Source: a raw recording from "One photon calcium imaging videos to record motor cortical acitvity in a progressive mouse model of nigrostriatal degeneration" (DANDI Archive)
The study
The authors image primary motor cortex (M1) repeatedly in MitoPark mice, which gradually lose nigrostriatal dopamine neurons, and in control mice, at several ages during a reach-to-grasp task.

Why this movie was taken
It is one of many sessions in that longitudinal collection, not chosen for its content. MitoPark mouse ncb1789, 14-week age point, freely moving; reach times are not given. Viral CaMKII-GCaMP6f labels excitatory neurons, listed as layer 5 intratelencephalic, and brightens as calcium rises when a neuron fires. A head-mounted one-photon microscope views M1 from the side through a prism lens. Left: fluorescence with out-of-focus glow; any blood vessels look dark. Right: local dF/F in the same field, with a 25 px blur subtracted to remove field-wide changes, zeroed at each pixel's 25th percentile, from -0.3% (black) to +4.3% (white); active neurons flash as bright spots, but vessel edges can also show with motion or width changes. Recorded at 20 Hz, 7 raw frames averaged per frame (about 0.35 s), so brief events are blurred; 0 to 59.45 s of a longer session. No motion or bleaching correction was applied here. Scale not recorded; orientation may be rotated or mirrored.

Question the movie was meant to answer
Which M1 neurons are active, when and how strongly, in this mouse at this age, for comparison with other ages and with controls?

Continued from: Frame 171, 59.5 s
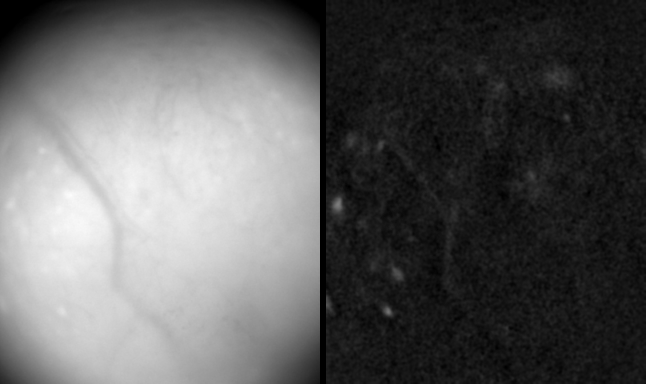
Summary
Excitatory M1 neurons, listed as layer 5 intratelencephalic, integrate synaptic input. When they spike, calcium enters and GCaMP6f brightens; clearance then dims it. Over this minute, small, changing sets of neurons were active, mostly on the near side of the large vessel. After a sparse start (0 to 3.8 s) and a quiet spell (5.2 to 6.3 s), staggered recruitment followed at 7.7 to 11.5 s. The lower neuron's calcium climbed for about 2 to 2.5 s to similar peaks at 14.0, 38.5 and 53.5 s, each time with a thin process, probably a dendrite. Other near-side cells took turns at 17 to 21 s; a mixed ensemble built up at 25.5 to 27.6 s and dissolved by 31.8 s. The lower edge cell was nearly silent at first, active for most of the time from 24 s, and strongest at 47.2 s. Cells across the vessel were generally weaker, partly perhaps because they were out of focus.

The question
Partly. The movie shows which cells were active and roughly when, including recurring ones: the lower neuron (0.0, 14.0, 38.5, 53.5 s), the upper edge neuron (10.5 to 22 and 37 to 56 s), the lower edge cell, the lower of the opening pair (0.0 and 25.5 to 30 s) and the edge cell of 0.0, 24.8 and 59.5 s. Strength can only be compared within a cell: out-of-focus glow dilutes dF/F, the 25th-percentile baseline makes frequently active cells look dark when silent, and spikes are not resolved. Brain shifts stayed below one pixel but make weak signals uncertain, as at 18.9 and 29.7 s. One minute from one mouse, without reach times, cannot reveal an effect of dopamine loss.

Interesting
1. The lower neuron's process brightened while the soma was climbing and faded within about 1 to 2 s of each peak. At equal soma brightness it was visible on the rise but not on the fall, in all three episodes, so it did not simply drop below detection. Back-propagating spikes in a dendrite that clears calcium faster would explain this; layer 5 neurons in visual cortex also have slower calcium signals in the soma than in dendrites (PMC6974354). I am confident of the repetition, less of the mechanism. Two-photon imaging of soma and dendrite at higher speed would test it.

2. Several neurons dimmed slowly, but the pace was mostly a property of the cell: the lower neuron decayed with a time constant near 4 s every time, the upper edge neuron with 2 to 2.7 s, and briefly active cells with about 1 s. Slow clearance, or buffering by abundant indicator, fits this better than firing that always tapers alike. Repeatable decays also appeared in one-minute clips from two control mice, with slower typical values (about 3 and 4 s), so slow decay is not evidence of parkinsonism. Some tapering may add to it, as in the compact cell at 28 to 34 s. Simultaneous electrophysiology would separate these.

3. At the near side's upper end, two neurons about half a cell width apart seem to share one spot: one active at 0.0 s, the other from 2.8 s and again at 29.7 and 57.4 s. The offset is several times larger than any brain shift, but a single irregular cell is possible. If real, a simple region of interest would merge them and invent a false recurrence. Demixing the motion-corrected full session would test it.

